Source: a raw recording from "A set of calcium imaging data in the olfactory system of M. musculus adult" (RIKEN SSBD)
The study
In vivo two-photon GCaMP imaging of the adult mouse olfactory system (sensory neuron cell bodies, their axon terminals in glomeruli, mitral/tufted cells), comparing activity during nasal airflow and during odors at several dilutions.

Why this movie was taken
It is one trial of a series that also includes increased-airflow trials. Odor: amyl acetate 1:2000 (inferred from the file label). The tissue is olfactory bulb glomeruli, with signal from mitral/tufted cell dendrites (inferred); GCaMP variant not recorded. Artificial sniffing, one cycle per 0.6 s (inferred). Stimulus times are not recorded; onset at about 43 s is inferred from signal timing in sampled trials of the series; offset unknown. Both panels show the same 449 x 24 µm strip, 0.66 µm per pixel, enlarged 3x. Top: gray fluorescence, fixed contrast, lightly smoothed. Bottom: dF/F against the mean of 36-41 s, 4 µm blur, offset not subtracted: black no change, red +30%, yellow +80%, white +150% or more, blue -25%, cyan -50%. 273 frames, 0.102 s apart, each the mean of 3 scans, from 36.0 to 63.8 s of a 70 s recording. No motion or bleaching correction. No glomerulus is labelled.

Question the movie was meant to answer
Does fluorescence along the strip change around the inferred odor time, where, in which direction, and for how long?

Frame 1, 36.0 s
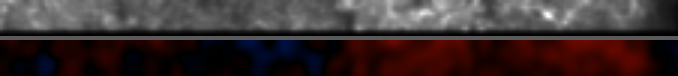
The strip crosses the glomerular layer of the olfactory bulb, where sensory axons expressing the same odorant receptor converge on spherical glomeruli and release glutamate onto the dendritic tufts of mitral and tufted cells. Those tufts probably carry the GCaMP here, so fluorescence reports calcium entering as they depolarise and fire. Periglomerular and short-axon cells, unlabelled if this inference holds, inhibit both sensory terminals and tufts. At 449 µm, the strip could span several mouse glomeruli, typically 50-100 µm or more across, each with its own receptor tuning. Olfactory sensory neurons are known to respond to airflow pressure as well as odorants, so artificial sniffing alone can drive some glomeruli rhythmically. Amyl acetate will test which tufts are excited, suppressed or unmoved relative to that airflow-driven background.

No odor is expected yet, about 7 s before the inferred onset, but the tissue is not uniformly quiet. Tufts beyond the dark gap near mid-strip, where bright processes stand out, sit modestly above their own 36-41 s mean, while those on the other side are near it or slightly below. One frame cannot separate a sniff-locked or spontaneous calcium rise from slow drift or a small focus shift; its recurrence at the 0.6 s cycle would favour airflow.

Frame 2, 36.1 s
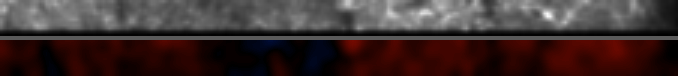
The tufts show no clear event across this 0.1 s, about a sixth of one artificial sniff. Beyond the mid-strip gap they stay modestly above their own 36-41 s mean. On the other side, many tufts move from near their mean to slightly above it, while a patch just before the gap remains slightly below. This makes the two sides less different than they looked at 36.0 s, so that contrast should not yet be read as a stable difference between glomeruli.

The shift is only a few percent and diffuse, and no individual process brightens clearly in the raw fluorescence. A weak airflow-driven depolarisation shared by many tufts could produce it, but so could shot noise or slight brain movement. GCaMP typically decays over hundreds of milliseconds, so it would blur successive sniffs and leave only a shallow ripple. Only repetition every six frames or so would support sniff locking.

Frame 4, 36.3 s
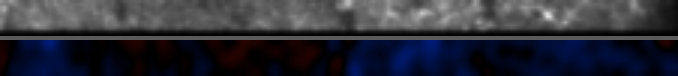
The tufts beyond the mid-strip gap have lost their modest elevation and now sit several percent below their own 36-41 s mean; those at the opposite end dip too. The rise had already faded by 36.2 s, and most of the swing below the mean came in the next 0.1 s. Slow drift therefore no longer explains the early elevation beyond the gap.

The tufts just before the gap do not share the drop: they move from slightly below their mean to patchily around or above it. A uniform change in illumination is thus unlikely. Calcium clearing between sniffs, in glomeruli that differ in airflow sensitivity or phase, could give this pattern. However, the fall is fast for typical GCaMP decay, and bright processes keep their shape with little obvious dimming, so a small focus shift from breathing or pulse remains plausible. With under one sniff cycle seen, and odor not yet expected, this is not evidence of odor-evoked inhibition.

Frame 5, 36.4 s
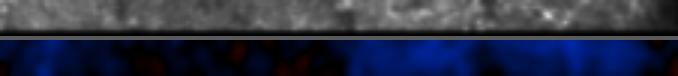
The mitral/tufted tufts beyond the mid-strip gap continue to lose fluorescence, as expected if calcium is being cleared between sniffs. Their dip deepens to about 10% below their own mean, and spreads toward the far end of the strip. It still begins abruptly at the gap, and a narrow band within this region falls less. Two neighbouring glomeruli separated by cell-poor or unlabelled tissue could produce that pattern, though no border is confirmed.

The tufts at the opposite end follow with about half that dip, while those just before the gap stay within about 1% of their mean, too small a change to read. The fall is therefore still confined to parts of the strip, which argues against dimmer illumination; a tilt or small depth shift of the tissue could still favour one part. The fall has now lasted several frames, so it is less likely to be shot noise. Recovery within the next sniff would favour airflow, though breathing motion could also recur.

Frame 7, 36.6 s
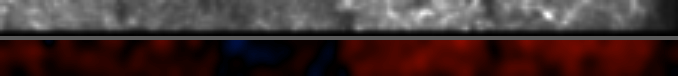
The mitral/tufted tufts beyond the mid-strip gap refill with calcium, most simply because the next artificial sniff drives airflow-sensitive sensory axons to release glutamate onto them. They climb from about 10% below their own mean, through near-baseline at 36.5 s, to roughly 10% above it. Their bright processes now brighten visibly in the raw fluorescence without changing shape, which weakens the focus-shift reading.

These tufts were also elevated at 36.0 s, one sniff period earlier, so the timing fits a 0.6 s cycle, although one repeat is thin evidence and breathing motion could still recur. The tufts at the opposite end rise more weakly, while a patch before the gap stays near or below its mean, as it did at 36.0-36.1 s. This patch may belong to a glomerulus with weak airflow drive, a different phase or local inhibition. The rise precedes the inferred odor onset by over 6 s, so it sets the background for judging amyl acetate.

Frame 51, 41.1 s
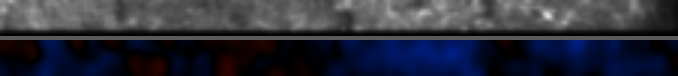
The mitral/tufted tufts are still in their pre-odor state: they fill with calcium and clear it once per artificial sniff, with no sustained change since 36.6 s. The dip now beyond the mid-strip gap is a phase of that cycle, not suppression. These tufts climbed from a trough near 40.6 s to about 10% above their mean at 40.8 s, then fell below it by 41.1 s. The peaks at 36.6 and 40.8 s lie seven 0.6 s cycles apart, which strengthens sniff locking.

Timing differs along the strip. Tufts just beyond the gap peak first and are back near baseline by 41.0 s; those past the narrow second gap stay elevated longer, and the opposite end peaks weakly at 40.9-41.0 s. Tufts just before the gap show no matching rise. Such staggering suits separate glomeruli with different airflow drive or local inhibition, and makes one uniform focus shift less likely, though uneven brain movement remains possible.

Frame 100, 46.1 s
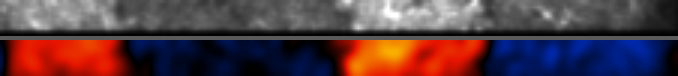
Amyl acetate, judging by the inferred onset, has recruited glomeruli in sequence and left some in a sustained response. From about 43.05 s tufts at the opposite end ignite, reaching about 90% above their 36-41 s mean by 43.5 s and falling nearly to baseline by 44.2 s. Tufts just before the mid-strip gap follow 0.1-0.2 s later with a single burst to about 45%, then return near baseline within about 1.5 s. Meanwhile the airflow-driven tufts on both sides of the second gap lose their sniff crest. Those between the gaps dip to about -14% before climbing from 43.6 s, about one sniff after the first glomerulus, to 55% at 44.3 s.

By 46 s the opposite end cycles between about 25% and 50%, and the tufts between the gaps between about 25% and 45%, nearly in antiphase. Both responses stop sharply at the borders of bands roughly 70 and 85 µm wide. With the burst-only band these are probably three glomeruli whose receptors bind the odor, separated by sensitivity, receptor kinetics, adaptation and feedback inhibition.

Tufts past the second gap now cycle between about -3% and -17%. This suppression began before their neighbour between the gaps was active, so that neighbour did not start it. Inhibition recruited by the earlier glomeruli is possible; so is weaker sensory drive, since suppressed mitral/tufted calcium elsewhere nearly always accompanied reduced glutamate input (PMC8059884). Tissue next to the opposite-end glomerulus changes little, arguing against strip-wide motion or bleaching.

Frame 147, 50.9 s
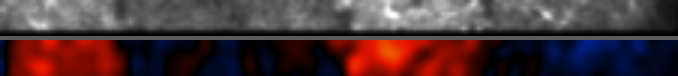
The odor response persists but is weakening about 8 s after the inferred onset. Tufts at the opposite end now cycle between roughly 10-20% and 35% above their means, and those between the two gaps between about 10% and 30%. Their sniff swing is hardly smaller than at 46 s, so what declines is the sustained calcium beneath it. Adaptation of sensory neurons, presynaptic inhibition or declining odor could explain this; bleaching is less likely, because tissue before the mid-strip gap stays near baseline.

The two glomeruli keep their opposite timing, peaking at 50.5 and 50.8 s, eight cycles after the earlier peaks. Before odor they peaked within about 0.05 s of each other. The opposite end and the tufts past the second gap have kept their sniff phase, so the shift belongs to the tufts between the gaps, which now crest about 0.35 s later in the cycle, or equally 0.25 s earlier. Receptor kinetics on top of airflow drive, or inhibition timed by the sniff, could move it.

Past the second gap, the whole cycle has drifted upward: crests recover from about -3% to just above baseline at 50.4-50.5 s, and troughs from about -17% to -13% at 50.8 s. Their suppression has therefore partly relaxed at both crest and trough, with the airflow rhythm preserved.

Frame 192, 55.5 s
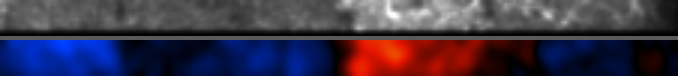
The odor probably stops at about 55.0 s, about 12 s after the inferred onset, because several glomeruli change together. Tufts at the opposite end lose their response: they fall from about 12% above their mean at 54.9 s to about 17% below it at 55.5 s, with no crest at 55.3 s, where their earlier rhythm predicted one. The band just before the mid-strip gap, which burst only at onset, drops to about -9% in the same half second. Between the gaps, tufts still cycle from about 7% at 55.3 s to 23% at 55.5 s, keeping their odor-period phase.

Offset is unrecorded, but in the increased-airflow trial of the same field the response also ends at about 55.3-55.6 s, which fits a fixed stimulus window. The glomerulus between the gaps may outlast the odor through higher affinity or slower receptor shutoff. The undershoots follow glomerular borders and spare the tissue between them, so bleaching cannot explain them. Adapted sensory neurons, lingering inhibition or mitral/tufted afterhyperpolarisation could remove even airflow drive.

Past the second gap, tufts step up in the same sniff: they crest about 13% above their mean at 55.2-55.3 s, and their trough lifts from about -10% to -3%. This release comes while their neighbour between the gaps is still active, so it follows the odor's end or the other glomeruli rather than that neighbour.

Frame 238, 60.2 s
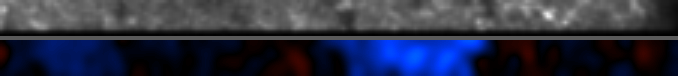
The odor response has now ended in the glomerulus between the gaps too, slowly and late. Its sniff crests shrink from 23% at 55.5 s through 14% at 56.1 s to 4% at 56.75 s, its cycle mean falls below baseline at about 56.7 s, and by 59.5-60.2 s it sits about 20% below with almost no modulation through a sniff. The tufts have lost airflow drive and resting calcium, probably through sensory-neuron adaptation, lingering inhibition or afterhyperpolarisation. Receptors that release the odor slowly could explain the delay.

The opposite end, which shut off first, was pinned near -19% with little sniff rhythm until about 56.2 s. It has since partly recovered to 5-12% below its mean, with a sniff crest near 60.0 s. The band just before the mid-strip gap was back at baseline by about 58.5 s. These recoveries argue against bleaching or cell damage, and suggest reversible after-suppression that ends at a different time in each glomerulus.

Past the second gap, tufts rebound above their pre-odor rhythm, cresting at about 17% from 55.8 to 57 s, then ease to a cycle of about -6% at 59.8 s to +11% at 60.0 s. The rebound was strongest while their neighbour was still shutting off and has weakened while it is silent. Release from that neighbour's lateral inhibition is therefore a poor explanation; recovery of their own sensory drive, or the end of inhibition from other glomeruli, fits better.

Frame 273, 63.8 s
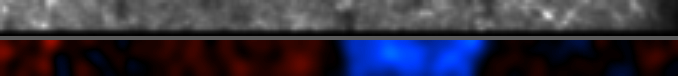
The glomeruli are returning to airflow-driven activity at different rates, about 20 s after the inferred odor onset. At the opposite end, tufts have regained their pre-odor calcium level and sniff rhythm, from about 5% below their mean at 63.4 s to 8% above at 63.7 s; their cycle mean reached baseline at about 62.5 s. Their earlier undershoot was therefore reversible.

Tufts between the two gaps remain about 20% below their mean, so their after-suppression has lasted about 7 s. A faint ripple has returned, with crests near 62.3, 62.9 and 63.5 s, 0.6 s apart and about a quarter of the pre-odor size. They fall within about 0.1 s of the pre-odor rhythm and far from the odor-period one. Airflow drive is probably resuming in its original phase, though some signal could spill over from neighbouring tissue. The sharp border still fits suppression confined to one glomerulus, through lingering inhibition, sensory adaptation or afterhyperpolarisation.

Past the second gap, tufts cycle between about -7% and +12%, only slightly above their pre-odor range, so their rebound has largely settled even though the neighbour remains silent. Full recovery of the silenced glomerulus is not seen before the movie ends.

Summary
Sensory axons sharing one receptor drive mitral/tufted tufts in each glomerulus, and GCaMP, probably in those tufts, reports the resulting calcium. From 36.0 to 43 s, tufts beyond the mid-strip gap cycled by about 10% around their mean at the 0.6 s sniff period; those at the opposite end cycled half as much, so airflow alone probably drove them. At about 43.05 s the opposite-end glomerulus jumped, reaching +90% by 43.5 s, fell nearly to baseline at 44.2 s, then held a sniff-modulated plateau that declined until about 55 s. The band just before the mid-strip gap gave a single burst to +45% and then stayed near baseline. The glomerulus between the gaps first lost its sniff crest, then rose from 43.6 s to +55% and outlasted the others, falling below baseline at about 56.7 s. Tufts past the second gap were suppressed from 43.1 to 55 s, then rebounded. The opposite end undershot to about -19% and recovered by about 62.5 s; the glomerulus between the gaps was still about 20% low at 63.8 s. The pattern fits odor excitation, suppression of some airflow-driven tufts, and after-suppression that was reversible where recovery was seen.

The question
Yes: fluorescence changes at the inferred odor time, in both directions. The opposite end rises for 12 s (43.05-55.0 s), then stays below its mean for about 7 s. The band before the mid-strip gap rises for about 1.5 s at onset and dips to about -9% from 55 to 58 s. The glomerulus between the gaps dips for half a second, rises from 43.6 to about 56.7 s, then stays suppressed to the end. Past the second gap, crests fall from about +8% to -3% and troughs to about -17%, easing during the response; both lift abruptly at 55.1 s. The narrow band next to the opposite-end glomerulus changes little.

The movie answers where, in which direction and when, except that the recovery between the gaps is cut off. In the increased-airflow trial of the same field, the narrow band rises, tufts on both sides of the second gap rise rather than dip at onset, and the band before the gap barely responds, so the odor pattern is not simply stronger airflow. That response ends at about 55.3-55.6 s, supporting a stimulus of about 12 s. Attribution to amyl acetate still rests on inferred timing and one trial.

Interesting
1. Two glomeruli open with a burst of under a second; one then resumes as a plateau and the other does not. Fast feedback inhibition or sensory adaptation could curtail the first response. I am confident of the shape, but not of the cause. Sensory-terminal imaging with and without GABA-B blockade would help separate them.

2. The excited glomeruli shut off at different times, the one between the gaps about 1.7 s later, and their after-suppression nearly abolishes sniff modulation. This could briefly mask airflow drive through adaptation, lingering inhibition or afterhyperpolarisation. The undershoots are well supported and bleaching is unlikely for the recovered ones; the mechanism is open. Known offsets, a concentration series and paired terminal and tuft imaging would test it.

3. During odor only the glomerulus between the gaps shifts its sniff phase, by more than half a cycle, and its faint returning ripple is close to the original phase. Tufts past the second gap keep their phase but are suppressed, starting before that neighbour responds and ending while it is still active. Lateral inhibition from that neighbour is therefore a poor explanation; other glomeruli or reduced sensory drive remain possible, and elsewhere suppressed mitral/tufted calcium nearly always came with reduced glutamate input (PMC8059884). I am confident in the phase shift, less so in the mechanism; repeated trials, a recorded sniff signal and glutamate imaging would test both.

